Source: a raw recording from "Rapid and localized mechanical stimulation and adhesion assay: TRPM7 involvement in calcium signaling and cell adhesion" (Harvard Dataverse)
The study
The authors vibrate a glass probe on a soft gel beside human umbilical vein endothelial cells (HUVECs) and image intracellular calcium. One series varies the gel coating; the other compares siRNA against the ion channel TRPM7 with non-targeting siRNA.

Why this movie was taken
It is one of many recordings in the siRNA series, from the non-targeting control (siRNA given 2 days earlier). Cells are on fibronectin-coated 20 kPa polyacrylamide at 37 C. Left: DIC. Right: same field, YPet/ECFP ratio of the Cameleon calcium sensor (higher = more calcium), log colour scale: blue <=1.5, cyan 2.0, green 2.7, yellow 3.7, red >=5. Brightness follows sensor fluorescence; colour in dim areas is unreliable. 40x widefield; about 0.4 µm per pixel (inferred). 43 unevenly spaced frames over 0-1230 s: 30 s apart at baseline, about 6-9 s just after each pause, then 10-30 s. Stimuli were logged in two imaging pauses, between frames 8 and 9 (210-419 s) and frames 26 and 27 (815-928 s). The vibration (about 207 Hz, probe 6 µm from the cell edge) is not filmed and the probe position is not logged. Smoothed and background-subtracted; no bleach or drift correction.

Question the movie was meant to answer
Does the calcium ratio differ before and after each stimulus, and if so where and for how long?

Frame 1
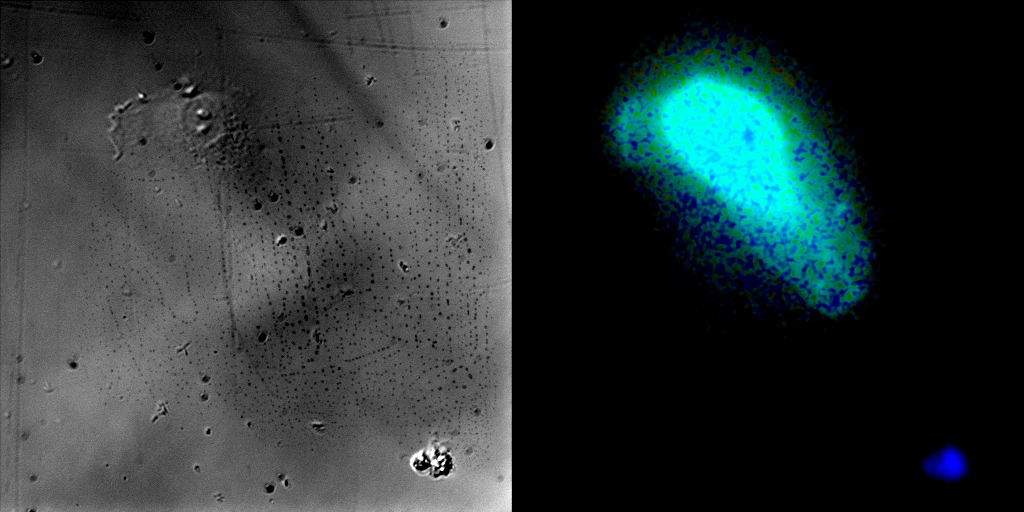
A single endothelial cell is at rest, holding its cytosolic calcium low and even before any stimulus. HUVECs keep free calcium near 100 nM by pumping it out across the plasma membrane and into the ER. It can rise when channels in the plasma membrane open, including stretch-sensitive ones and perhaps TRPM7, or when IP3 receptors release the ER store. Cameleon reports this because calcium-bound calmodulin folds onto its M13 peptide, bringing ECFP and YPet together and increasing FRET.

The cell grips the fibronectin-coated gel through integrins, so vibrating the gel nearby should pull on its adhesions and actin without touching the cell. This control cell should still have its TRPM7, making it the reference for the knockdown.

The cell is spread and polarised: a ruffled margin lies on one side of the nucleus, with its nucleoli, and granular organelles on the other. Beyond these a broad, flat extension tapers away, so thin that only the dim sensor signal shows it clearly. The ratio is about 2.0 throughout the thick cell body, with no hot spot or wave. The speckle in the flat periphery reflects too little sensor, not local calcium signals. The separate rounded clump, with a ratio at the bottom of the scale, is probably a dead cell or autofluorescent debris.

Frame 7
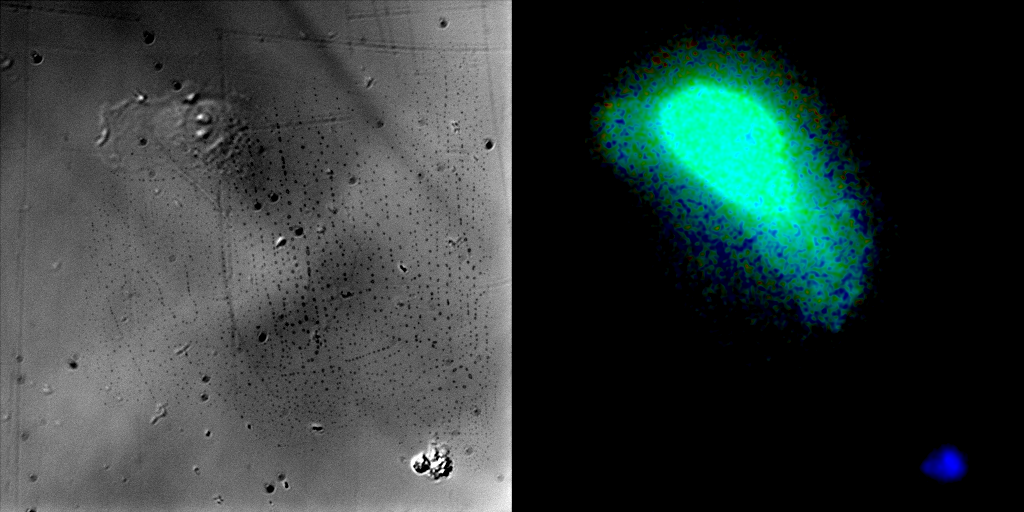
The unstimulated cell fires a spontaneous calcium transient. After two minutes near 2.0, the ratio jumps to roughly 2.4 across the cell body between 120 and 150 s, then falls most of the way back by 180 s, to about 2.1. The rise is largest at the lamella side, about 0.45, and smallest at the far tip of the extension, about 0.2. Gel detail and sensor brightness stay nearly unchanged, which argues against a lamp or focus change.

Endothelial cells in other studies produce such spikes when IP3 receptors open and calcium-induced release spreads the signal, with SERCA and plasma-membrane pumps then clearing it. That is probably the case here, but brief channel influx would look the same. The rise already fills the cell body in one frame, so at 30 s sampling its origin and true peak are lost.

The ruffled margin pushes outward by a few micrometres, probably through actin polymerisation. It was already reshaping before the spike, so the spike did not start it.

This cell's baseline is therefore not silent, and a single rise after vibration could be coincidence.

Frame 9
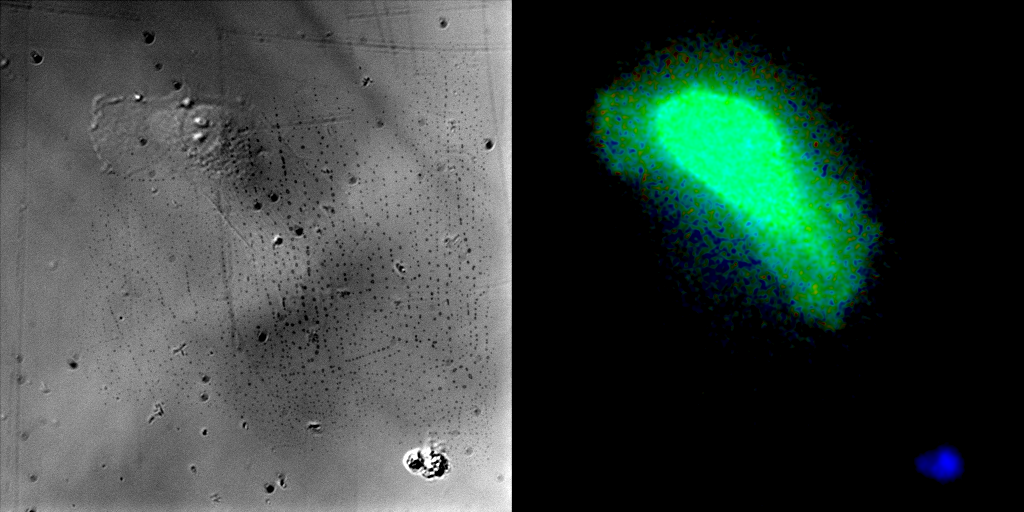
The cell now holds higher calcium than before the first stimulus. It had finished clearing its spontaneous spike, with the ratio at about 2.1 by 210 s. This is frame 9, so despite its label it was taken at 419 s, after the first imaging pause and its logged stimulus. The ratio is now about 2.3 throughout, but because the long extension started lower its rise, about 0.3, is nearly twice that of the body. The spontaneous spike had the opposite bias, weakest in the extension.

Vibration pulling on adhesions could have opened stretch-sensitive channels, including TRPM7, or triggered store release. In other HUVECs on vibrated gels, chelating external calcium abolished most responses [PMC3203865], which favours entry as the trigger. However, this rise in the body is smaller than the spontaneous one, and any onset or peak is hidden in the pause. It could be a decaying response, a sustained plateau or another spontaneous spike.

The margin has spread into a broader, smoother lamella, probably by actin-driven protrusion that began earlier. The extension also gives more sensor signal, perhaps because cytoplasm has thickened there, though a refocus during the pause could contribute.

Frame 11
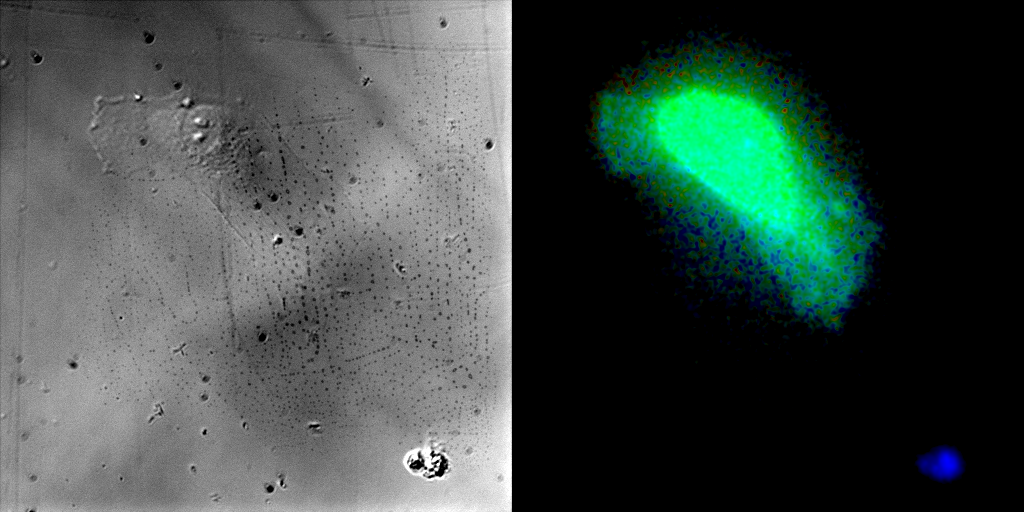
The cell body is holding its raised calcium rather than clearing it, while the excess in the long extension fades. These three frames run from 419 to 431 s, about 6 s apart, not the 59 s the labels suggest. The body stays near 2.3, with only frame-to-frame flicker, and the extension drops from about 2.3 to 2.1-2.2, step by step toward its far tip. The extension has little sensor, but the drop exceeds its resting noise. It could reflect faster clearance in a flat process with more membrane pumps per volume, or equilibration with the body.

The spontaneous spike lost about 0.26 of its 0.36 rise in 30 s. Over 12 s the body's steadiness therefore only weakly favours slow decay or a plateau over a similar spike already in recovery. Continued influx, perhaps through store-operated or stretch-sensitive channels, could balance the pumps, but the ratio cannot identify the source. No wave front crosses the body, and the lamella does little beyond slight ruffling.

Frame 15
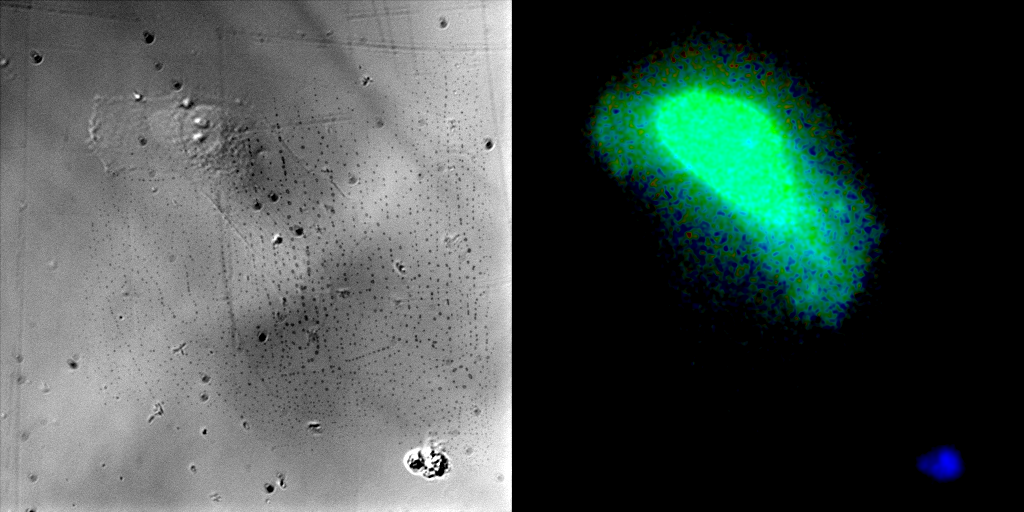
The cell gains a little more calcium, then begins to clear it. The body holds about 2.3, rises in one frame at 455 s to about 2.4, then falls to about 2.25 by 485 s. The late rise is largest on the lamella side, where the ratio reaches 2.45-2.5, and fades toward the long extension, which stays at about 2.1-2.2. The end that led when imaging resumed thus no longer does, and the opposite end is highest about 36 s after imaging resumed. It is only one frame, but it is several times the flicker of the resting cell.

A signal passed from the extension to the far end would look like this, with release from the ER helping it along, but a small separate spike would too. Like the spontaneous spike, this late rise favours the lamella side.

Calcium stayed high for at least 36 s after imaging resumed, so entry or release was probably still partly balancing SERCA and plasma-membrane pumps. The drop at the end suggests that supply is waning. A decaying response to vibration fits, as does a longer spontaneous event.

The lamella ruffles at its edge without clear net advance.

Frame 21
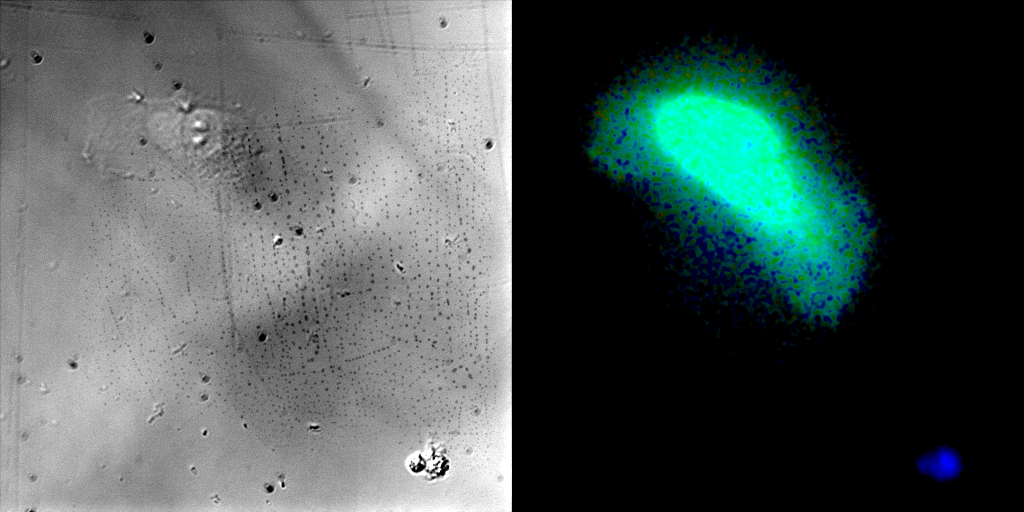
The cell has cleared the calcium it held after the first stimulus. The cell-body ratio falls from about 2.25 at 485 s to 2.16 at 515 s, then stays near 2.15 to 665 s, close to its level before the pause, with only flicker and no second spike or wave. The long extension sits at or slightly below the body, as it did at rest, but its sensor signal is too weak to show a real gradient.

The body was therefore back near its starting level about 95-125 s after imaging resumed, each 30 s step removing roughly half or more of the excess. Entry or release has probably subsided, leaving SERCA and plasma-membrane pumps matching the resting leak. A transient response to vibration fits, but so does spontaneous activity.

The lamella keeps remodelling while calcium is steady: its lower corner creeps out a few micrometres and its edge thins, probably through actin-driven protrusion that needs no global calcium rise.

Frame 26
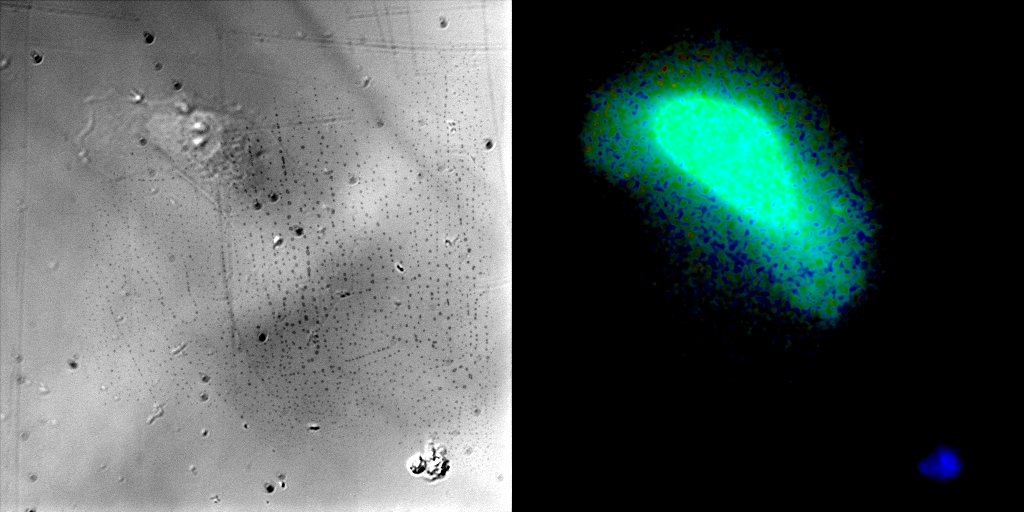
The cell is at rest again, holding low calcium for the full interval before the second stimulus. This is frame 26, taken at about 815 s, so at up to 30 s per frame the interval lasted as long as two and a half minutes. The cell-body ratio stays near 2.1-2.15, and its slight dip and rebound in the last two frames are no larger than the flicker. The clump stays low, and the long extension follows the body within its noise.

Resting leak and pump extrusion therefore seem balanced, with no sign of continued entry after the first response. No spontaneous spike appears, though one much shorter than the sampling gap could be missed. This gives a cleaner baseline than before the first stimulus, but one earlier spike still means a single rise could be chance.

The lamella is still remodelling: its outer edge advances a few micrometres and gathers into a curved ruffle, while its lower border fades from view, probably by thinning or retracting. Protrusion and loss of edge at different sites suggest local actin and adhesion turnover at steady global calcium.

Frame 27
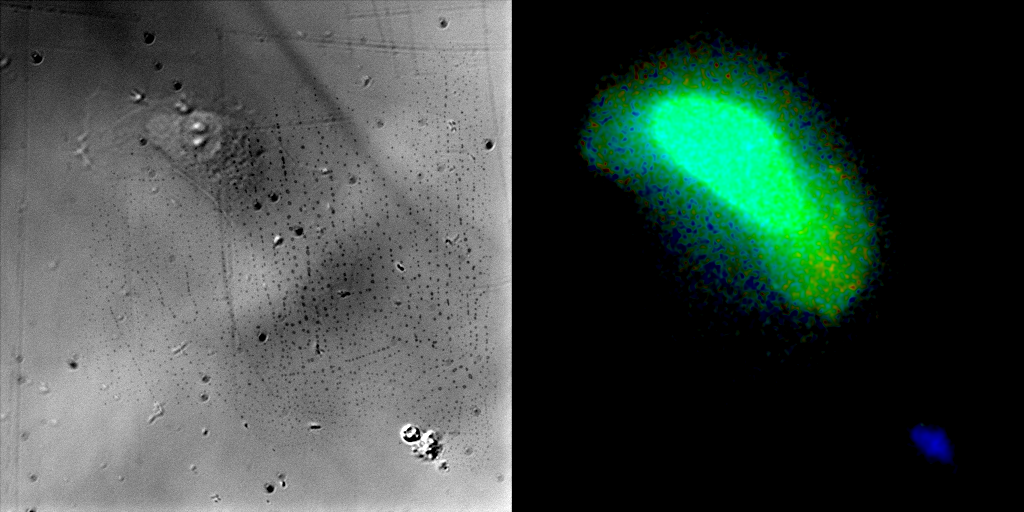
The cell holds more calcium than before the second stimulus, and this time the rise is clearly polarised. This is frame 27, taken at 928 s, after the pause. The ratio is only slightly up around the nucleus, at about 2.2, but climbs to roughly 2.4 toward the long extension and about 2.6-2.8 within it. The margin on the opposite side has barely changed, which argues against a uniform background error. The extension is dim, but its rise, about 0.7, is far beyond its noise and beyond anything it did in the spontaneous spike.

The extension also led slightly after the first stimulus, so the repeat strengthens the link to vibration. Local entry through stretch-sensitive channels, possibly TRPM7, could explain it, as could store release or the extension's high membrane-to-volume ratio. In other HUVECs, strain and local calcium rises were greatest nearest the probe [PMC3203865]. The probe position is not logged, but a particle just beyond the extension's tip was displaced by several micrometres during the pause, and the loosely attached clump past it shifted by about 10 µm, while other gel marks stayed put. The probe was therefore probably at this end. The onset is still hidden.

The lamella's curved ruffle has flattened along most of its edge.

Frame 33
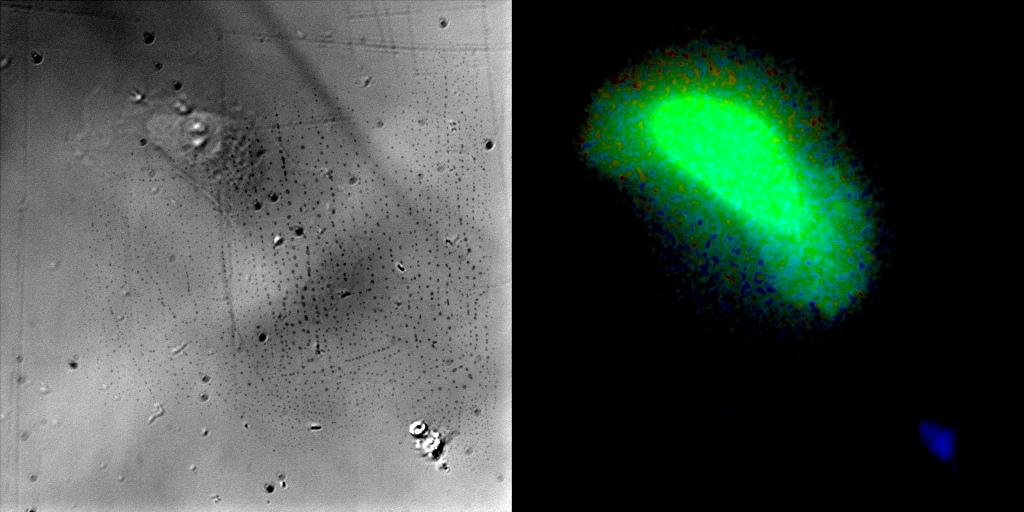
The calcium signal moves through the cell: the long extension declines while the rest fills, and the gradient reverses. The frames are 5-8 s apart, 928 to 968 s. The extension falls from about 2.8 to 2.6 in the first two steps and to 2.3-2.4 by the end. Meanwhile the nuclear region climbs from 2.2 to 2.5 in about 20 s, so that for a moment the whole cell stands near 2.5. The nuclear region and the far, lamella side are highest at 961 s, at 2.5-2.7, about 33 s after the extension was seen at its highest. In the last step the whole body starts to fall together. Opposite trends within one cell rule out a uniform background or lamp error.

The response therefore probably began in or near the extension and spread inward. Buffered calcium diffuses slowly over tens of micrometres, so IP3 spread or calcium-induced release probably helped; in other HUVECs, blocking phospholipase C or emptying the ER confined most vibration responses to part of the cell [PMC3203865]. Pumps in the flat extension may explain its early decline. A weaker version of this shift, from extension to lamella side, followed the first stimulus, which suggests a repeated pattern, but the trigger remains unseen.

The lamella's ruffled edge fades, probably by flattening or thinning.

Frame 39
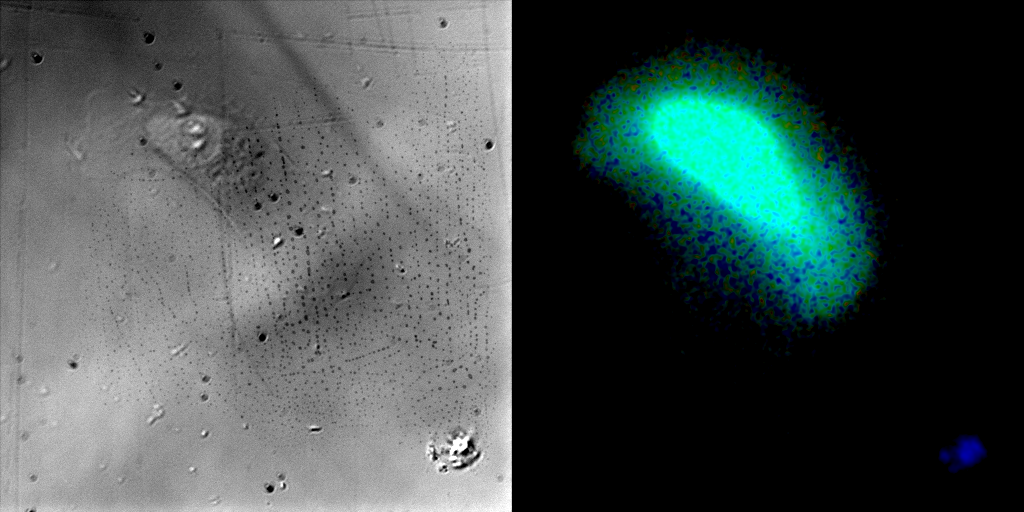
The cell clears the second calcium response. The long extension is ahead, already near 2.1-2.2 at 980 s when the body is at 2.3, but the cell body itself falls almost as one: the end next to the extension, the nuclear region and the lamella side pass half-recovery within about ten seconds of each other. Around the nucleus the ratio drops from about 2.4 at 968 s to 2.13 at 1020 s, then holds near 2.1, at or just below its level before the stimulus. With no bleach correction, that small undershoot means little.

Most of the fall thus takes about 50 s of an interval lasting nearly two and a half minutes. The near-synchrony suggests that release or entry stopped across the whole body together, so pumps cleared it everywhere at a similar rate; only the extension, which rose first, also recovered first. SERCA and plasma-membrane pumps have probably outpaced a waning supply, about as fast as they cleared the spontaneous spike. Two transient, extension-leading rises after two pauses make vibration the likelier cause, though both onsets remain unseen.

The lamella gathers a ruffle, then respreads, mostly after calcium has settled, consistent with local actin turnover.

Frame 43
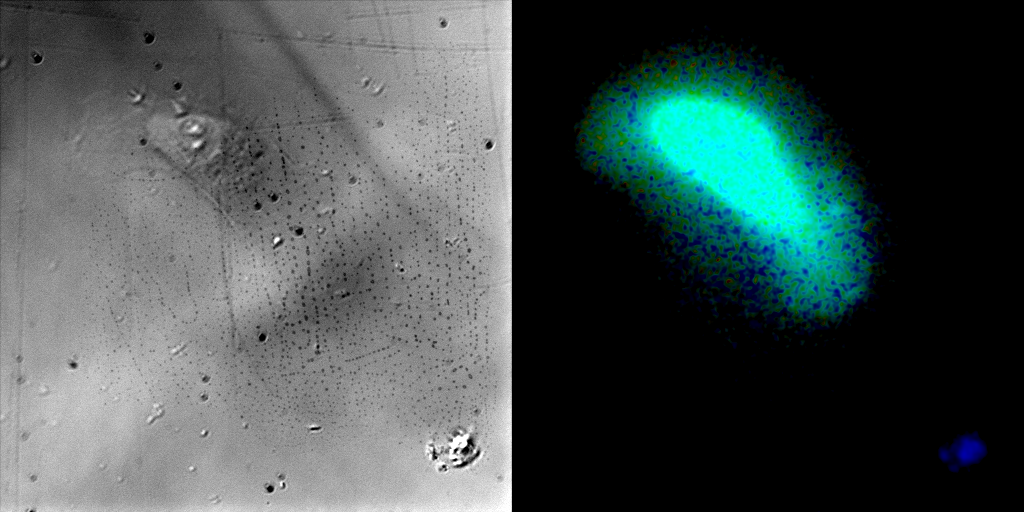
The cell is back at rest and stays there to the end of the recording. Over these last two minutes, the cell-body ratio holds near 2.08, with the extension slightly lower, as it was at rest. No spike, wave or second rise appears, so resting leak and pump extrusion are probably balanced again. Any downward drift is no larger than flicker and could be uncorrected bleaching.

This quiet end shows that the second response was transient: the ratio was already up in the extension when imaging resumed, then rose around the nucleus, and was back to baseline about one and a half to two minutes after imaging resumed. The first response ran a similar but weaker course. Two post-stimulus rises favour vibration as the cause, but the early spontaneous spike and unseen onsets leave chance open, and one control cell cannot implicate TRPM7.

The lamella keeps remodelling at resting calcium: a ruffle thickens at its outer edge, then flattens and loses contrast by the last frame, while the margin stays spread.

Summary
A HUVEC keeps cytosolic calcium low by balancing leak against SERCA and plasma-membrane pumps. Opening membrane channels or releasing the ER store tips that balance, and Cameleon reports the rise. Vibrating the gel should pull on integrin adhesions.

This cell rested near a ratio of 2.0, then fired a spontaneous transient to about 2.4 at 150 s, mostly cleared by 180 s. When imaging resumed after the first stimulus (419 s), the body stood near 2.3. It stayed raised, with a last rise to 2.4 at 455 s that was strongest on the lamella side, then fell to 2.25 at 485 s and 2.16 at 515 s and held near 2.15 until 815 s. After the second (928 s), the long extension stood at 2.6-2.8 while the nuclear region was only at 2.2. Within about 33 s the extension fell and the body climbed to 2.5. The body was back near 2.1 about 90-120 s after imaging resumed and quiet to 1230 s. Meanwhile the lamella on the other side kept spreading and ruffling.

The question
Partly answered. The ratio differed after both stimuli. Between frames 8 and 9 the body rose by about 0.2, from 2.1 to 2.3, and the extension by about 0.3. Recovery ran from frame 15 and was nearly complete by frames 16-17, 95-125 s after imaging resumed. Between frames 26 and 27 the rise was strongest in the extension, about 0.7; frames 27-32 show the body filling, by about 0.4, as the extension declined, and frames 33-37 show recovery. Both onsets and perhaps both peaks fell in the pauses, so true durations are unknown. The spontaneous spike (frames 5-7, about 0.36) was larger than the first body response and about equal to the second, but it was weakest in the extension tip, where both later rises led. Three other control cells were free of spikes before their stimulus and all were raised after it. Vibration is therefore the likely, not proven, cause. One control cell cannot test TRPM7, and a TRPM7-siRNA cell checked beside it also responded.

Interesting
The second signal led in the extension, opposite the protruding lamella. It could mean a sensitive, probably trailing end with more adhesions, channels or ER release sites, or simply the end nearest the probe. The second is favoured: a particle just beyond its tip was displaced during that pause, and in a TRPM7-siRNA cell filmed the same day the signal began at the same side of the field. In other HUVECs, vibration responses needed external calcium, and their spread through the cell depended on phospholipase C and the ER store [PMC3203865]. I am confident of the gradient reversal, less so of its origin. Filming during vibration with the probe at each end, with and without external calcium or IP3-receptor block, would test this.

The cell spiked before any stimulus. Spontaneous firing might share its release machinery with the vibration response. The spike is clear, the link a guess. Long unstimulated and sham-pause recordings would give the spontaneous rate; store depletion would test the source.

The lamella advanced and ruffled through long quiet periods, so protrusion probably needs no global calcium rise. I am fairly sure of the mismatch, but local flickers would be lost in its dim signal. A membrane-targeted sensor with faster imaging, plus calcium chelation, would test it.

